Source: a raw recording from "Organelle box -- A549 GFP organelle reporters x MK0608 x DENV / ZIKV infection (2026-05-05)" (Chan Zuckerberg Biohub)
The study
Live human A549 lung adenocarcinoma cells carrying one GFP organelle marker and one mCherry virus reporter are imaged with or without dengue or Zika virus, in the antiviral MK-0608 or its solvent DMSO.

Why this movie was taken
It is one of 16 fields of well D2 (uninfected, DMSO), a control without virus or drug; well D3 is uninfected with 30 µM MK-0608. Fields may overlap and are not independent replicates. Top left: GFP-tagged G3BP1, a stress granule marker, as a maximum projection that may not span the whole cell depth. Top right: label-free phase, one plane. Bottom left: mCherry pAL40, a dengue infection sensor; from general knowledge, such sensors are anchored in the endoplasmic reticulum and enter the nucleus once cut by the viral protease. Bottom right: merge, GFP green, mCherry magenta. Spinning-disk confocal, 0.353 µm per pixel, only 4 frames, at 0, 6, 12 and 18 h after the first, so cells can move, divide or detach unseen between frames. Contrast is fixed, gamma 0.7; the brightest parts can saturate. No correction for bleaching, drift or focus.

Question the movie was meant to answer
Without virus or antiviral, how are G3BP1 and the sensor distributed, and do they, cell shape or cell number change over 18 h?

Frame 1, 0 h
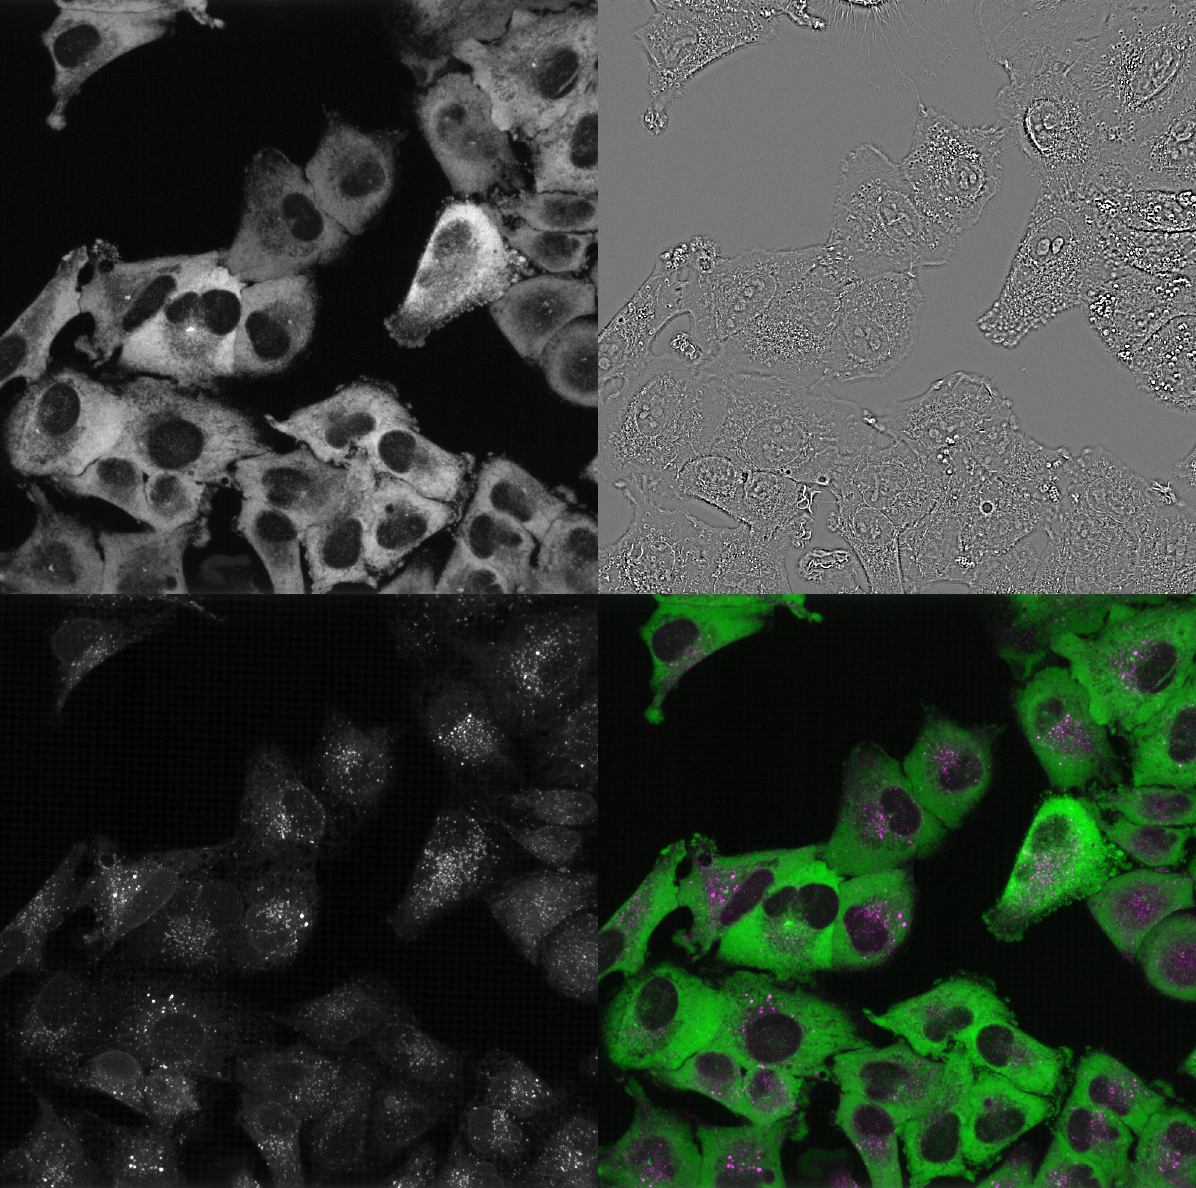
These A549 cells are uninfected lung carcinoma cells growing as spread, partly joined epithelial islands, with roughly a third of the substrate still open, and they show little sign of translational stress. G3BP1 is an RNA-binding protein that normally stays dispersed in the cytosol. When translation initiation stalls, released mRNA lets it condense into stress granules, a response that flaviviruses are known to limit [PMC6613768]. Here G3BP1 fills the cytoplasm and is largely excluded from the nuclei, without the scattered cytoplasmic granules of a stress response. At least eight cells instead carry one small G3BP1 spot or tight cluster close to or over the nucleus, most obvious in a strongly labelled cell with two nuclear profiles. One spot per cell in that place suggests a centrosomal accumulation, though a lone condensate is possible. G3BP1 level differs between neighbours, probably through uneven expression or cell thickness.

At the upper edge, a mostly out-of-view rounded cell hangs on radiating retraction fibres, so it may be in mitosis, but its nucleus and G3BP1 cannot be read.

The sensor should stay on ER membranes unless viral protease frees its mCherry to enter the nucleus. Faint nuclear rims in several cells fit an ER pool continuous with the nuclear envelope. Nuclei also carry a weak diffuse signal, close to that of the cytoplasm between puncta, which may include light from above and below; a small cell in the lower island has a somewhat brighter one. The brightest signal sits in perinuclear puncta, probably lysosomes, where acid-resistant mCherry can persist after its carrier is degraded. In one lower cell the sensor also fills a round vacuole that excludes G3BP1, which fits an endolysosomal lumen.

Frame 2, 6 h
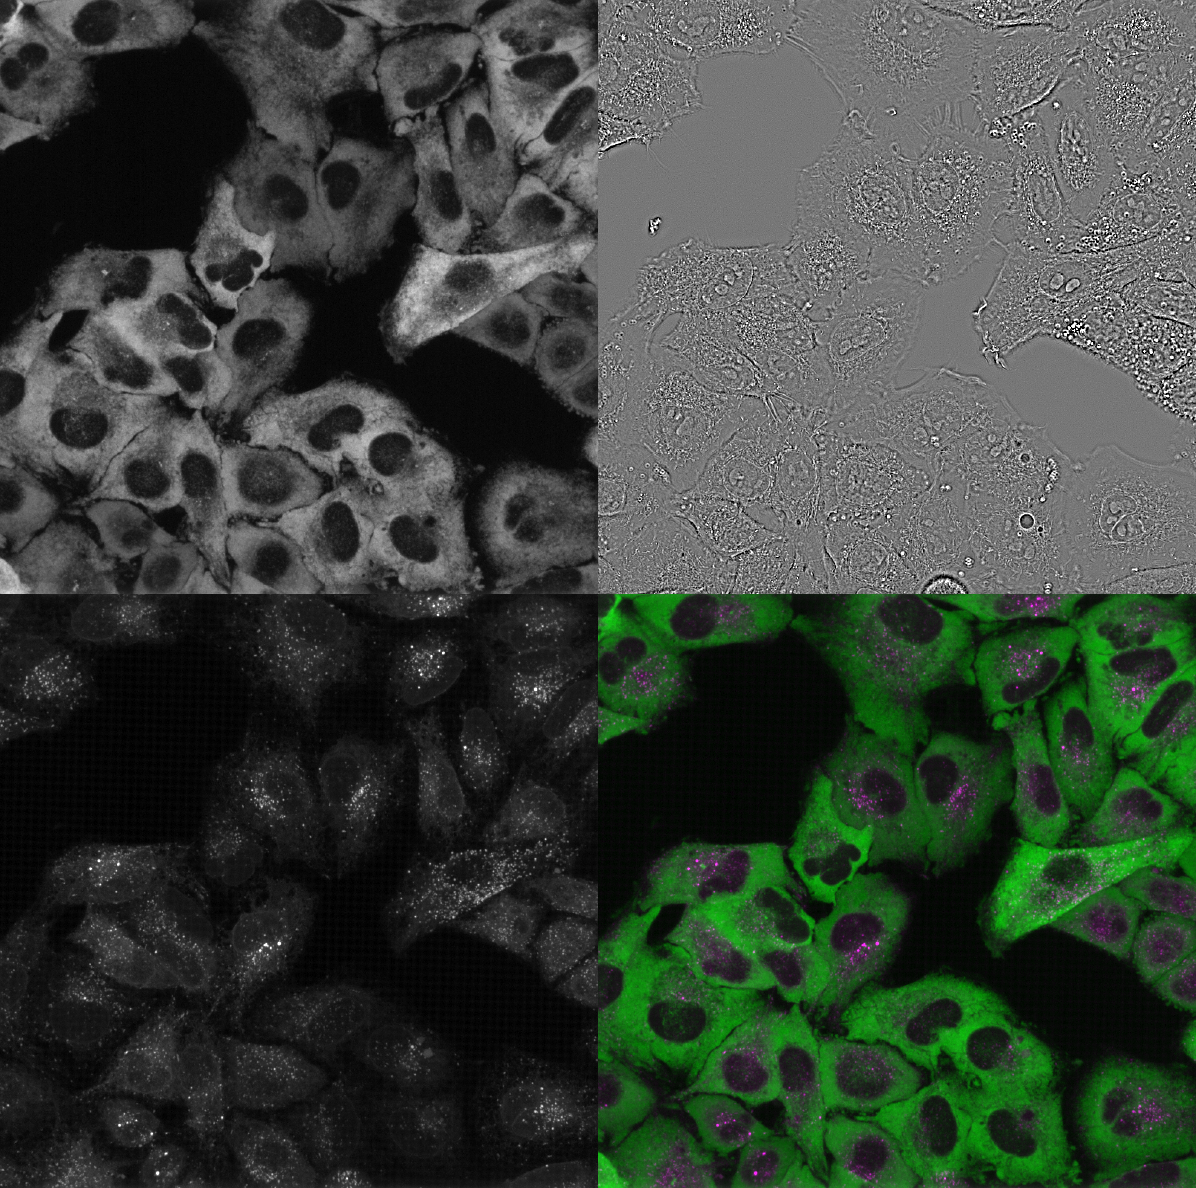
These uninfected cells keep migrating, spreading and closing up their islands without showing a translational stress response, and open substrate has fallen from about 30% to 17% of the field. A broad, flat cell now stands where the rounded cell hung on retraction fibres and reaches the central pair, bridging part of the gap; it may be that cell, or a daughter, respread. Other cells, one with two nuclei, have entered the formerly bare substrate beyond the opening. More nuclei are in view, but division and migration into the field cannot be separated across 6 h.

The cell that was brightest in G3BP1 has stretched from about 56 to 77 µm, with its sensor puncta spread more widely. Its outline grew by about a quarter while its summed G3BP1 signal stayed nearly constant, so its lower brightness fits flattening rather than loss of protein.

G3BP1 remains diffuse and outside the nuclei, with single spots still present in several cells. The earlier binucleate cell cannot be identified; two strongly labelled cells with lobed nuclei near its old position may be its daughters after an abnormal division, but this is a guess. A rounded cell at the lower edge could be mitotic or detaching.

Sensor signal still sits mostly in perinuclear puncta, and the nuclei keep the same weak level relative to nearby cytoplasm, so time and crowding have not mimicked viral cleavage. A second lower cell now has small vacuoles filled with sensor.

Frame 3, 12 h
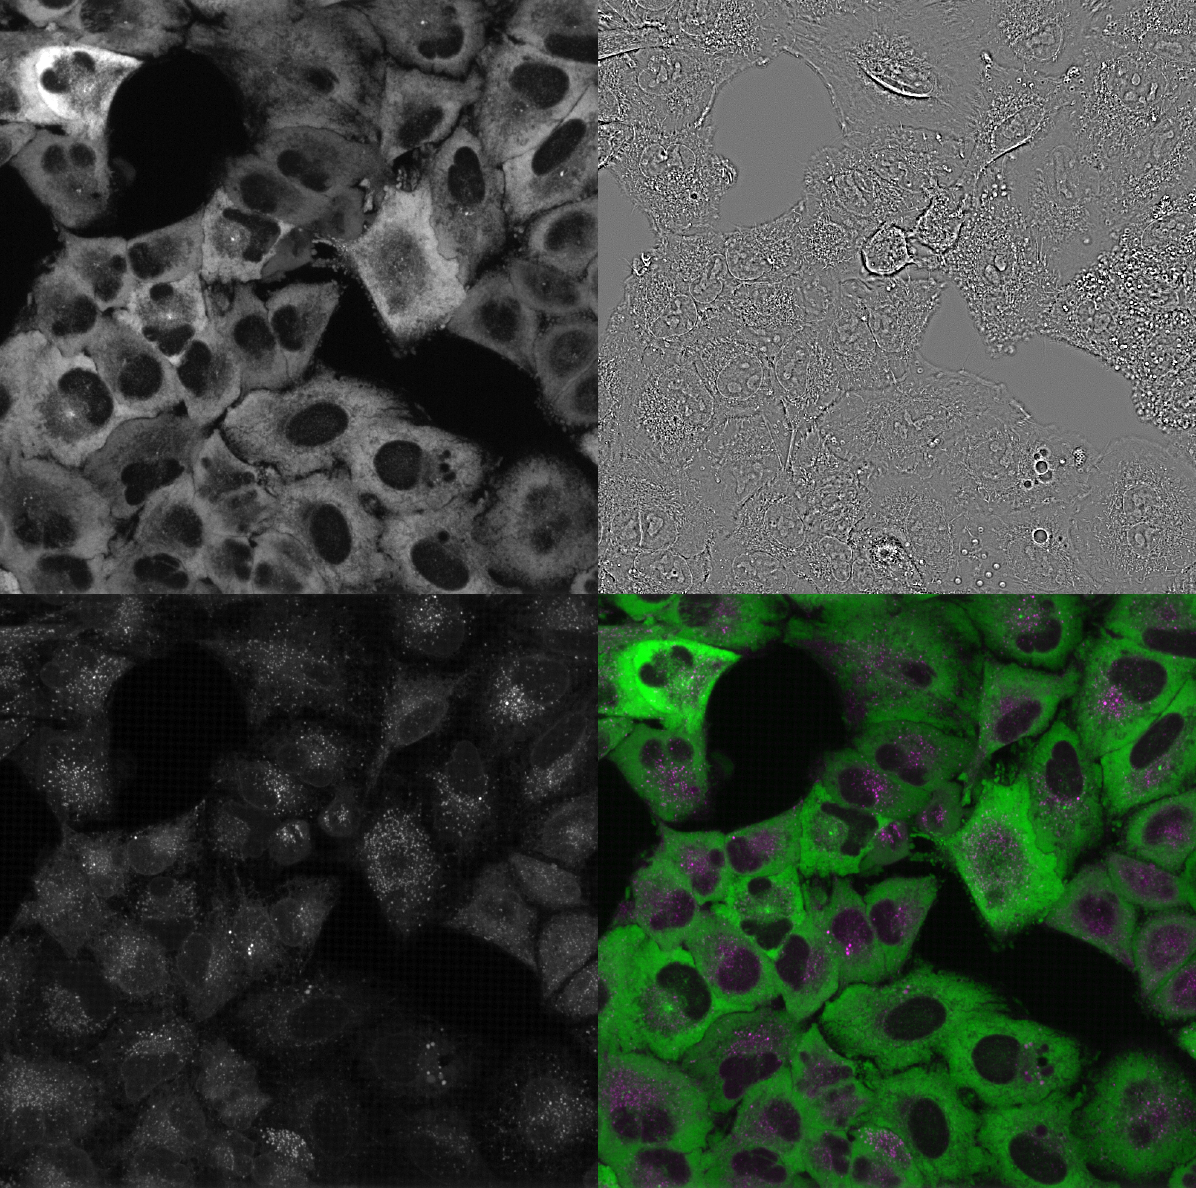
The uninfected cells keep closing their gaps and probably dividing, still without a stress response; open substrate is down to about 9%. A binucleate cell, probably the one previously at the border, has crossed the upper opening and met the cells below, splitting it into a rounded hole and a smaller gap at the edge of view. The smooth, inward-curving edge of the very bright G3BP1 cell above it suggests contractile tension. Two small, rounded neighbours in the centre are joined by thin strands and are probably recent daughters not yet respread, although detachment is possible. Just below, two similar cells occupy the position of one earlier cell with bright sensor puncta, also fitting division.

The formerly elongated, strongly labelled cell has shortened from about 77 to 54 µm and is frayed at one end, as if its tail retracted. Its area and total G3BP1 barely changed, so it has changed shape without shrinking. G3BP1 now overlies its nucleus, probably because the projection includes cytoplasm above it.

Many cells show a single G3BP1 spot beside the nucleus, as at the start, which favours a standing centrosomal accumulation over stress granules. The lower cell whose small vacuoles held sensor now has a cluster of larger ones: one still holds diffuse sensor, the largest appears empty, and bright puncta sit around them. This fits swollen endolysosomes, which seem to have enlarged over 6 h. The sensor otherwise remains punctate, with no general nuclear shift.

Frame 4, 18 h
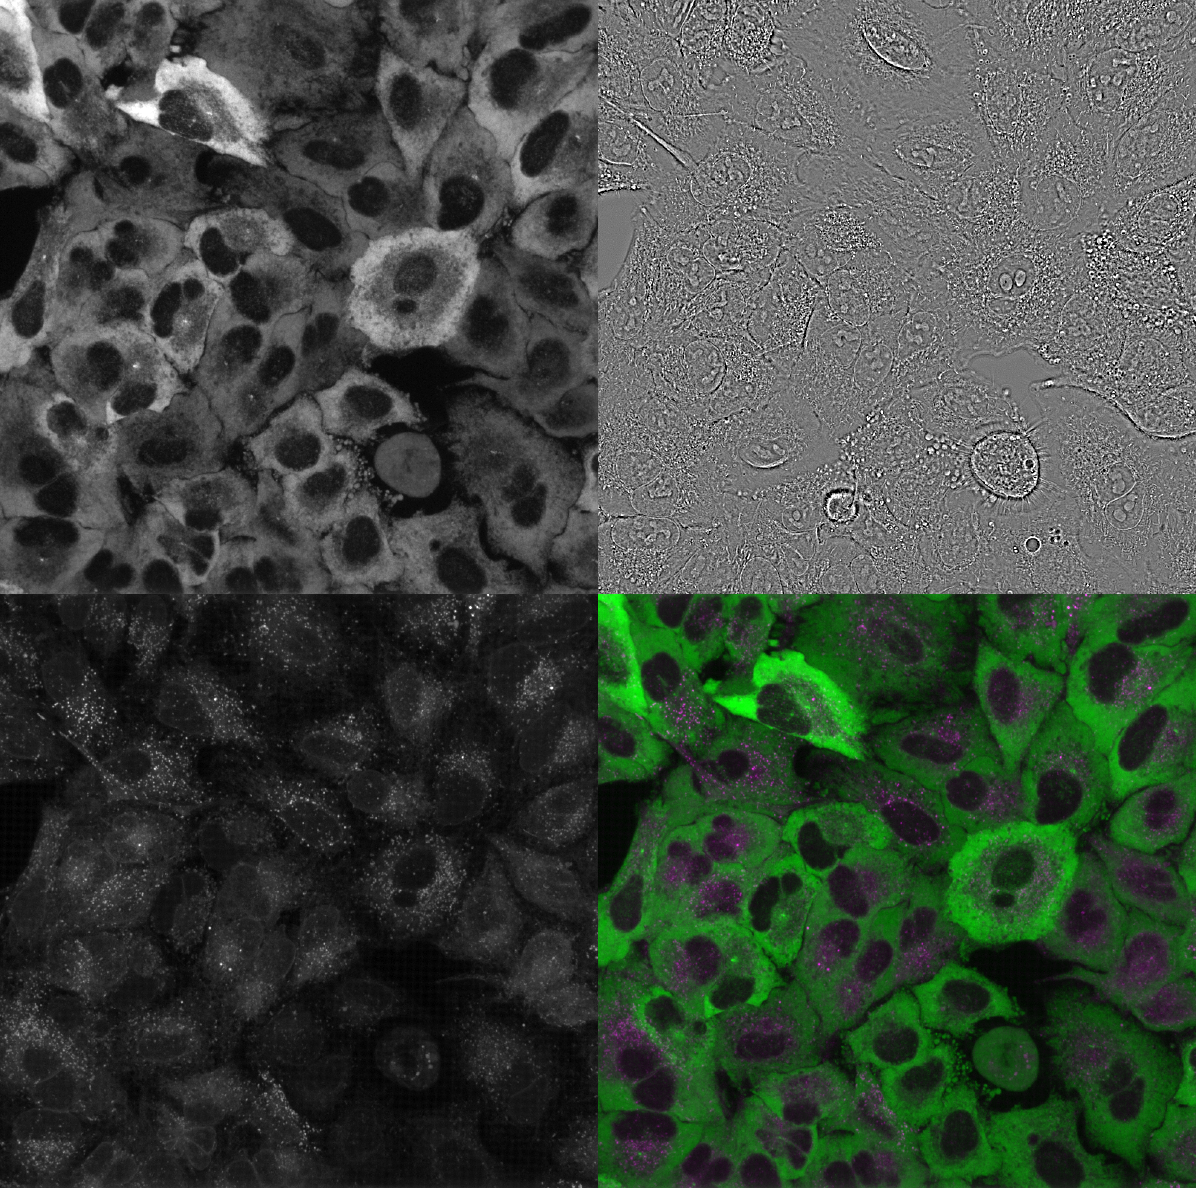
These uninfected cells have nearly completed a sheet by spreading and migrating into free substrate, and at least one is probably dividing. The rounded upper hole is essentially closed. The gap at the edge of view and the lower opening persist, each only about 250 to 280 µm², so open substrate is near 1%. A very bright G3BP1 cell now lies across the hole's former upper edge, with a narrow tail, and another sits at the field edge; either may be the earlier edge cell, or both its daughters, but six hours make identity uncertain.

Beside the lower gap, a rounded cell about 23 µm across, held by radiating retraction fibres, has G3BP1 throughout, with no dark nucleus, only a faint central streak, and sensor signal pushed from its centre. This fits mitosis: nuclear envelope breakdown mixes cytosol and nucleoplasm while chromosomes and spindle exclude G3BP1 or ER. It occupies the vacuolated cell's position and keeps a vacuole and bright sensor bodies on the same side, so it is probably that cell. Small G3BP1-containing vesicles lie between it and its neighbours; they may be blebs or pieces left by either during retraction.

The strongly labelled cell has become broader and rounder, again with little change in total G3BP1, exposing its nucleus and a smaller body about 10 by 5 µm, a large micronucleus or small second nucleus. A faint patch beside this nucleus at 0 h suggests it may be old. The two central rounded cells are no longer recognisable, probably respread.

Across 18 h, crowding and shape changed, but G3BP1 formed no widespread granules and the sensor stayed punctate and perinuclear.

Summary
Uninfected A549 cells spread, migrate and probably divide until their islands merge, while G3BP1 remains mostly dispersed in the cytosol. G3BP1 condenses with mRNA released from stalled translation, so its dispersed state argues against a strong stress response. Without viral protease, the sensor should stay ER-anchored. Faint nuclear rims fit that pool, and the brighter perinuclear puncta are probably lysosomal, a reading helped by vacuoles that fill with sensor.

At 0 h, bare substrate covers about 30% of the field and separates the islands, and a rounded cell at the edge of view may be in mitosis. By 6 h, cells bridge part of the substrate (17% bare). At 12 h (9%), a bridging binucleate cell has split the upper opening into a rounded hole and an edge gap, the lower opening remains, and paired or rounded cells suggest recent division. By 18 h (about 1%), the rounded hole is essentially closed and two small gaps remain, one beside a probably mitotic cell with G3BP1 throughout and ER sensor excluded from its centre. The central rounded pair seen at 12 h is no longer recognisable; respreading is likely, but detachment or movement is possible. The strongly labelled cell elongates by 6 h, shortens by 12 h and is broad and round at 18 h.

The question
The movie answers this partly. All four frames show diffuse cytoplasmic G3BP1 without widespread granules, and a punctate, perinuclear sensor without general nuclear entry: nuclei keep a weak signal, about 0.9 of the neighbouring non-punctate cytoplasm, throughout. Brief granule episodes could fall between frames. Median G3BP1 brightness within cells falls by about a quarter, and the brightest sensor puncta dim by about 30 to 40%, but the mean sensor signal in cells is nearly unchanged. Other fields of this well dim similarly in G3BP1. In the strongly labelled cell, outline area rises from about 1,100 to 1,500 µm² while summed G3BP1 stays constant, so spreading explains its dimming; elsewhere bleaching, focus and turnover remain possible.

Cell shape clearly changes as gaps close and crowding rises. Nuclei in view rise by eye from about 30 to just over 50, but division, immigration and multinucleate cells prevent a growth estimate. The 18 h mitotic candidate shows that G3BP1 over the nuclear region need not mean infection. One field cannot represent the well or test MK-0608.

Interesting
1. Many cells carry one G3BP1 spot or tight cluster beside or over the nucleus, in at least eight cells already at 0 h and still at 18 h. It could be a centrosomal accumulation or a solitary condensate; I am moderately confident that it is not an ordinary stress response. Pericentrin and eIF4G or PABP staining would distinguish these, as would cycloheximide, which dissolves many stress granules.

2. The very bright G3BP1 cells at 12 and 18 h form no obvious granules. In other work, G3BP1 overexpression can trigger granules [PMC13036192], so these cells may lie below that threshold, or the tag may weaken condensation. Alternatively, some brightness may reflect thickness. I am fairly sure of the pattern, not its cause. Quantifying total G3BP1 and titrating arsenite would test this.

3. Lobed, double or fragmented nuclear profiles appear in every frame, and one broad cell clearly shows a small extra body at 18 h that may have been there from the start. Chromosome missegregation or failed cytokinesis is plausible, although overlapping cells could mimic it. My confidence is moderate. An H2B reporter imaged every few minutes, with a membrane marker, would reveal their origin.

